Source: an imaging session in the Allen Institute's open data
# A neuron that minds one millimetre, and a neuron that fires at the wrong time

In this session a mouse earned 73 water rewards by means of a single neuron in its motor cortex, whose activity drew a drinking port towards its mouth. Another neuron in the same patch gave enormous responses to about two thirds of those rewards and ignored the rest. It looked like an unreliable reward cell. In fact its response depended on where the port had stopped. With the port fully in, it answered 28 of 29 rewards. With the port one millimetre further away, it answered none of 17, although the mouse licked just as often in the first two seconds.

The neuron in charge of the port was odd in a different way. It showed no sign of learning, and it fired in long runs between trials, when firing only delayed the next chance of water. It also stood apart from a group of cells that woke up at the start of most trials. The session shows how differently three parts of one cortical area can relate to the same task.

## The circuit and the task

Layer 2/3 of the primary motor cortex contains excitatory neurons that combine sensory input with signals about the animal's own movements, and pass the result to deeper output neurons and to other cortical areas. Here 23 hand-picked cells were followed in a field 0.8 mm wide, about 125 µm below the surface, in the upper part of this layer, in a six-month-old female mouse. Her excitatory neurons made the calcium indicator GCaMP6s, which brightens when a cell fires. Activity is given as the percentage rise above a cell's baseline fluorescence (ΔF/F). The indicator is slow, so a "burst" below means a large calcium event, presumably many spikes.

One cell, the conditioned neuron, controlled the port. Each trial began with the port withdrawing and a tone sounding. Whenever the neuron's fluorescence exceeded a threshold, the port advanced in steps of about half a millimetre. If it covered 6 mm within ten seconds, the next lick released water. The port could go on for one more millimetre before that lick, and then stayed where it was. A new trial began only once the neuron had been quiet for half a second. There were 103 trials in 28 minutes (the last, cut short, counts as a miss), preceded by about three minutes of recorded rest.

In published work on this task, mice typically improve within tens of trials, and the conditioned neuron's activity roughly doubles by trial 40 while most neighbours change little (Daie and colleagues, 2026, bioRxiv preprint, PMC12991118). This session had an extra ingredient. Blue light came on about two seconds after each reward and immediately after each miss, for a median of 2.4 seconds. It was probably optogenetic stimulation, but the records do not name its target or the material injected into the brain months earlier. The cells could not be seen during the light or for just over a second afterwards, which hides a quarter of the session.

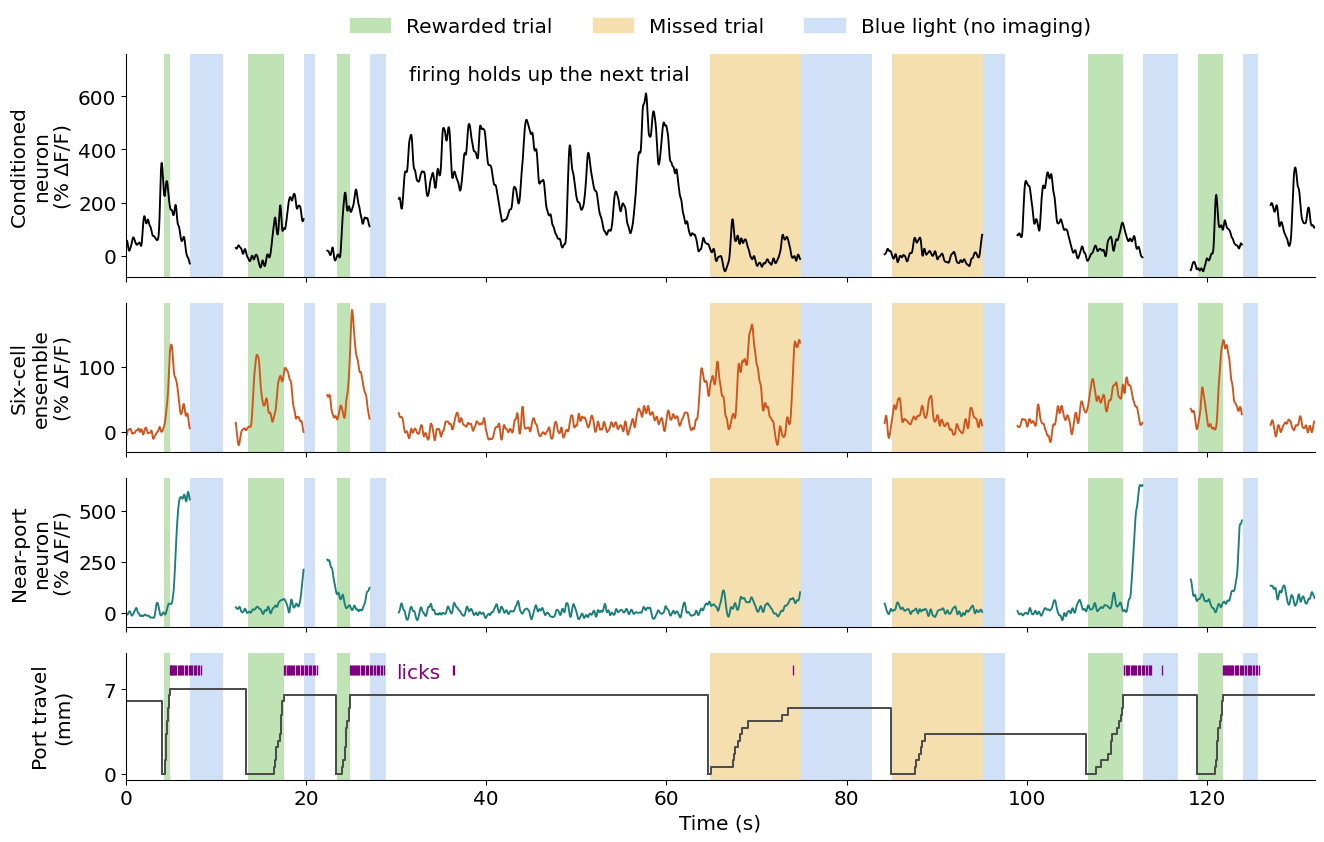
These two minutes, chosen to include the longest wait of the session, show all three players. The conditioned neuron wins three quick rewards, then fires for more than half a minute to no purpose, then stays almost silent through two trials. A six-cell ensemble is active in trials and quiet through that long run. The third trace, which I call the near-port neuron, comes alive only during drinking.

## 1. One neuron distinguishes port positions a millimetre apart

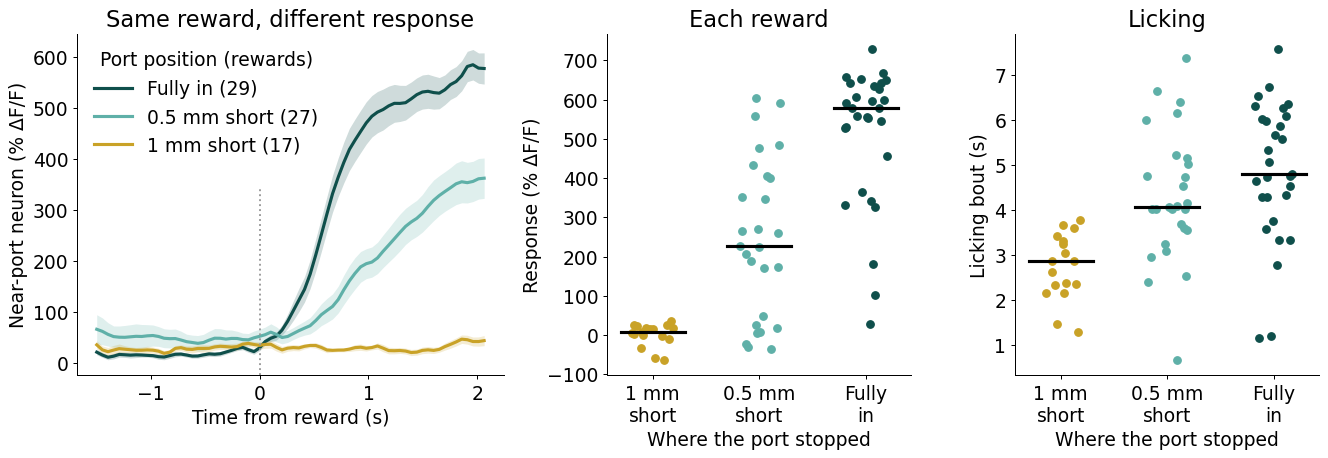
Because the port overshot by a variable amount, the task ran an unplanned experiment: the same valve opening was offered at three distances, reconstructed here by counting the port's steps. The near-port neuron's median response, one to two seconds after reward, was 578% with the port fully in, 227% with it half a millimetre short, and 7% with it a millimetre short. Counting any rise above 75% as a response, it answered 28 of 29, 19 of 27 and 0 of 17 rewards. The rank correlation with position was 0.77, and the same in each half of the session. No other cell exceeded +0.36.

The neuron did not anticipate the water. With the port fully in, it began to rise about a quarter of a second after the rewarded lick and reached half its peak at 0.7 seconds. It produced no large events during rest.

Lick count does not explain the difference, since the tongue touched the port about 16 times in the first two seconds at all three distances. The manner of licking did change. With the port fully in, each contact lasted 51 rather than 41 milliseconds, and the bout went on for 4.8 rather than 2.9 seconds. Yet on two late trials the neuron responded strongly during bouts of only 11 licks.

A more serious rival is that strong bursts of the conditioned neuron cause the overshoot, and might also excite the near-port neuron directly. Burst size did predict the response (correlation 0.70). But that fell to 0.24 once position was allowed for, whereas position kept a correlation of 0.45 after allowing for burst size, bout length and time in the session. Position also survived allowing for brain motion (0.73). Some influence of burst size remained among the fully-in trials, so distance may not be the whole story.

Neurons in the tongue and jaw region of mouse motor cortex are known to encode lick direction (Mayrhofer and colleagues, 2019, Neuron, PMC6859494). My guess is that this cell similarly reflects the geometry of drinking: a shorter tongue reach, a different jaw posture, or the port touching the face. It could also reflect how much water reached the mouth. Whichever it is, variability that looked like neural noise largely followed a tiny difference in the animal's situation.

## 2. The conditioned neuron earned rewards without improving

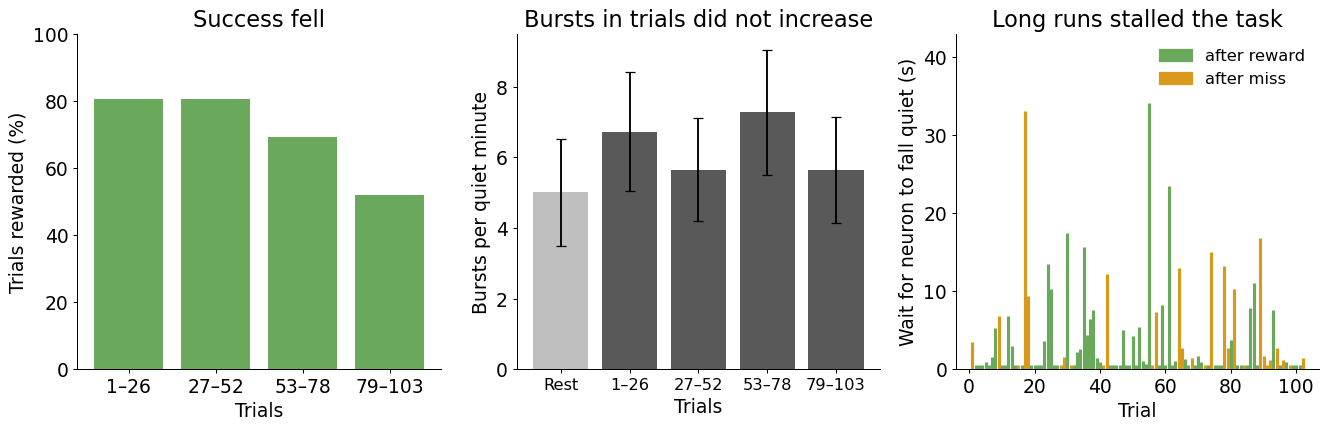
Success fell across the four quarters of the session, from 81% and 81% to 69% and 52%. The conditioned neuron itself hardly changed. Its average activity during trials had no trend (correlation with trial number 0.00). In the second before reward it averaged 142% for the first half of the rewards and 141% for the second.

The fairest measure is how readily the neuron began a burst, defined as a rise past 150% after at least half a second of quiet. During trials it did so 6.3 times per quiet minute, with no rise from quarter to quarter. At rest, with nothing to gain, it did so about five times, an estimate from only ten or so bursts. The figure's error bars show the counting uncertainty, which covers this difference. Replaying the resting activity through an approximation of the task's rule would have won about 58% of trials (uncertainty roughly 46 to 72%), against the 71% achieved. Spontaneous firing could therefore account for most of the rewards.

About thirteen rewards needed no full burst. The threshold was close enough to baseline for small events and measurement noise to inch the port in. This creep ran at 0.6 to 0.7 steps a second in every quarter, so a drifting baseline probably explains little of the decline in success. The mouse licked less in the last quarter, a median of 19 licks per reward against 32 at first, so she may have been losing interest.

One result points the other way: successful trials became faster, from a median of 6.3 seconds in the first quarter to 3.1 in the last. But slow successes were being replaced by misses, and rewards per minute dropped from 2.9 to 2.0. A plausible reason for the lack of learning is that there was little pressure to learn, because the neuron's existing habits already paid on four trials in five.

## 3. Its longest runs came when they were useless

The conditioned neuron was more active during the task than at rest, averaging 96% against 66%. Of all its visible signal above threshold, 70% fell between trials and only 13% while it could move the port. It fired in long runs that held up the next trial for more than five seconds on 26 occasions and more than ten on 14. The longest wait was 34 seconds. Waiting for it to fall quiet consumed 21% of the session.

The small share inside trials is mostly built into the rules, since a trial starts only when the neuron is quiet and ends soon after it fires. Resting activity replayed through those rules also put only 19% of its signal inside trials. But it did not reproduce the long waits: in the replay, waiting took 8% of the time and almost never passed ten seconds.

Misses offer another test, because they end on a timer. In 27 misses the neuron was quiet as time ran out. About four seconds later, when it could be seen again, it was active in 16 of them. After comparable quiet spells at rest or within trials, the figure was about a quarter.

Something in that gap therefore seems to switch the neuron on. It may prefer the state the mouse relaxes into after trying, or it may respond to the blue light, which fills most of the gap. Longer pulses were not followed by more activity (correlation −0.10), and only one of four test pulses before the task was followed by a clear burst, but that is too little to rule the light out.

## 4. A ready-made ensemble answers the trial start, and the conditioned neuron stands apart

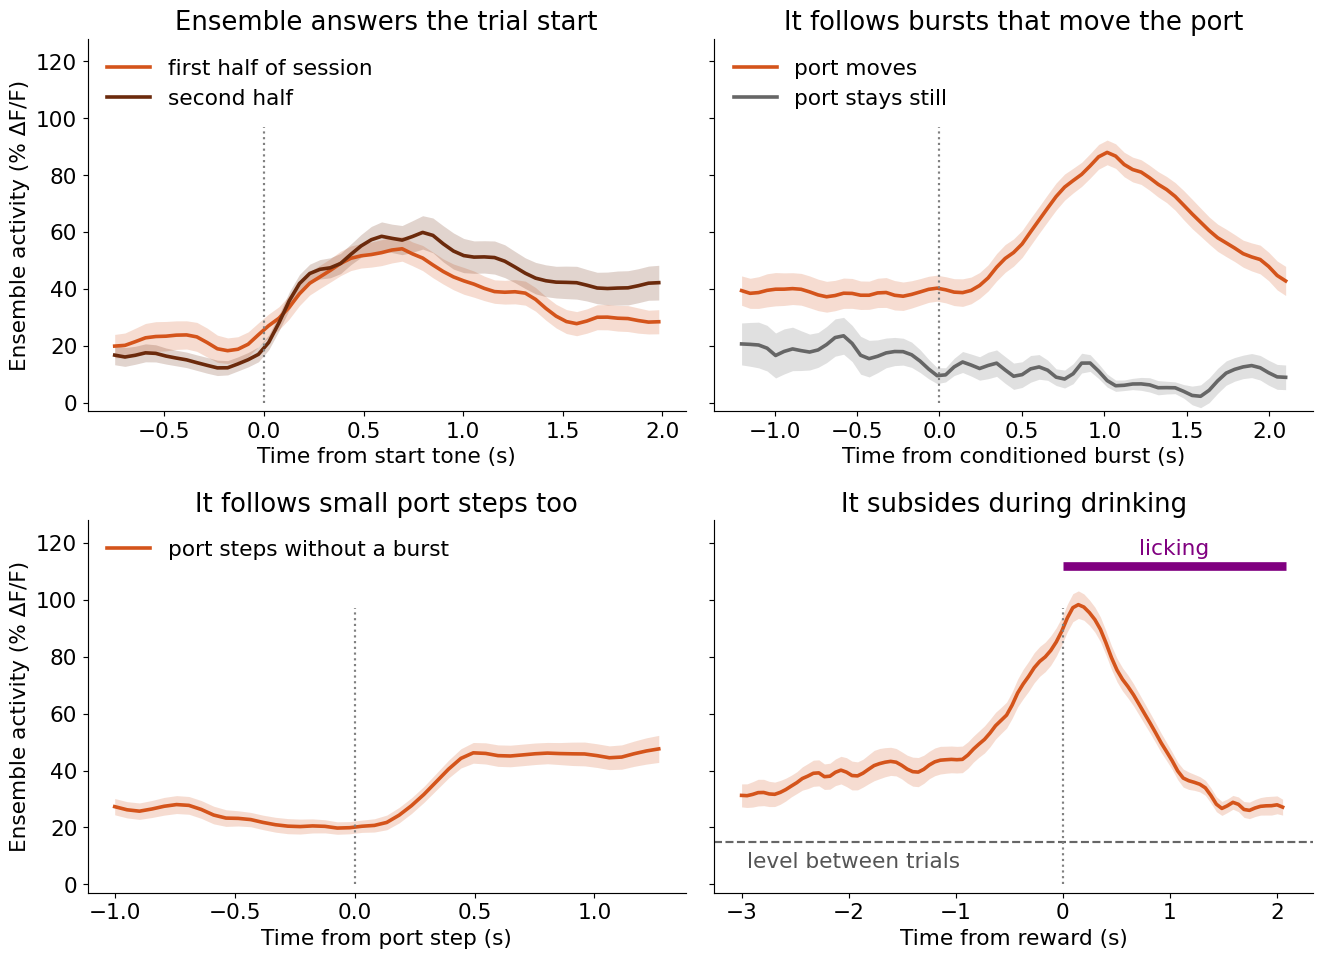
Six of the other cells tended to fire together during rest, in brief shared events. The task recruited this same group, picked out from the resting data alone. At trial start the ensemble rose by 32 percentage points, reaching half its peak about 0.15 seconds after the tone. Since the port withdrew just before the tone, either could be the trigger. The ensemble averaged 38% during trials and 15% between them. Its opening response was similar before successes and misses (34 and 27 points, not reliably different).

Seventeen of the 22 non-conditioned cells brightened at trial start, but that overstates the number that fired. Each measurement includes glow from surrounding axons and dendrites. Only seven cells, four of them in the ensemble, clearly exceeded the rise common to the field.

The ensemble probably follows movement or arousal. Brain displacements of around a micrometre, an indirect sign that the mouse was moving, accounted for 27% of its variance, compared with 3% for the conditioned neuron. Some of that could be optical artefact, although after the tone the ensemble rose before the coarsely sampled displacement did.

Of the 17 cells outside the ensemble, only the conditioned neuron was negatively correlated with it over the task (−0.11). That overall figure reflects the rules, which keep the neuron's firing mostly outside trials, and it vanished once task phase was allowed for. A weak opposition remained between trials (−0.15, beyond what time-shifted traces gave, p < 0.01). It was similar at rest (−0.17), though not significant in so short a recording. Shared background glow would push it the opposite way. In keeping with this, the neuron began only 2 bursts per quiet minute in the first second of a trial, against 7 later on, a comparison resting on just three early bursts. Its aloofness may reflect how it was chosen: in the published work, conditioned neurons were picked partly on their trial-start response, which was typically weak.

Motor cortex is known to contain both neurons enhanced and neurons suppressed by movement, as shown by intracellular recordings in a deeper layer (Schiemann and colleagues, 2015, Cell Reports, PMC4451462). The conditioned neuron may be of the suppressed kind, perhaps held down by local inhibition when the ensemble is active. If so, the mouse faced an awkward problem, because becoming alert and active would work against the very cell she needed. That is a guess; a weak correlation cannot show inhibition.

## 5. The apparatus links cells that otherwise do not fire together

Within trials the correlation between the conditioned neuron and the ensemble turned positive (+0.15). The timing suggests why. The ensemble showed no build-up before a conditioned burst. It began to rise about 0.3 seconds after the burst and peaked at one second, far too late for a direct synaptic effect.

It also followed only when the burst had consequences. After 61 bursts that moved the port, the ensemble rose by 39 points. After 19 bursts of similar size between trials or at rest, with the port still and no tone following, it did not rise at all. The difference was reliable (p < 0.001). Water and tongue contact were not required, since the ensemble also rose after ten port-moving bursts with no lick in the following 1.3 seconds. Nor was the burst itself: on 85 occasions when the port crept forward after a pause, without any burst, the ensemble rose by 20 points.

The likely route runs outside the brain. The neuron fires, the port moves, the mouse hears or feels it and prepares to drink, and the ensemble responds. The mouse's state also differs between these conditions, so the comparison is not perfectly controlled. Still, an average aligned to reward would have shown these cells rising together and suggested a team that drives the port. Here the ensemble appears to be reacting to it.

## 6. Most of the field subsides during drinking

The ensemble peaked at about 100% some 0.15 seconds after reward. Within two seconds it had fallen to 28%, while the mouse was still licking six or seven times a second. This was a return to roughly its level earlier in the trial (36%, not reliably different), and still above its level between trials. Every cell but the near-port neuron was dimmer late in this period than at the moment of reward. Ten of the 22 non-conditioned cells fell significantly below their level two to three seconds before reward, although shared background contributes to that count.

Most of these cells thus follow the approach of the port and the start of a response more than sustained licking. One possible explanation is that brainstem circuits carry the licking rhythm once it is under way, while the rest of the body goes still. The near-port neuron climbs just as the others fall, which also shows that its signal is its own and not background glow.

## 7. The cells kept their roles, with one exception

The ensemble's response to trial start did not wear off. It measured 27, 29, 39 and 31 points in successive quarters, staying intact while success and licking declined. Nor did it depend on the time since the previous tone, which ranged from 7 to 47 seconds (correlation 0.03). A response to novelty would be expected to fade, so this one may reflect an event that still mattered to the mouse.

Which cells responded most was also fairly stable. The pattern across cells correlated between session halves at 0.71 for trial start and 0.67 for the arrival of reward. Alternate trials, which show the limit set by noise, gave 0.83 and 0.77.

Only one of the 23 cells changed its trial-start response reliably after allowing for the number tested. This ensemble member went from 4 to 14, 25 and 43 points over the four quarters, about a third of the gain coming from being quieter before the tone. The growth survived allowing for shared background and brain motion, and its response at reward did not grow. It may have gained input related to the trial start, or the mouse may have gradually adopted a movement that this cell prefers. Its baseline also dimmed by a quarter, so a slow optical drift could contribute.

## What this session can and cannot say

These are 23 selected cells in one mouse on one day, so the fractions are not a census of the layer. No pupil or body measurements were available, and every statement about arousal or posture is an inference. The blue light followed every completed trial, leaving no comparison without it. It could have interfered with learning, but this session cannot show that, and the animal's earlier training is unknown.

The firmest results are the near-port neuron's dependence on where the port stopped, the absence of growth in the conditioned neuron, and the ensemble's delayed response to bursts that moved the port. Together they suggest that these cells spent the half hour mostly reporting what the mouse was doing and encountering, while the neuron that had been given control showed no sign of using it better.

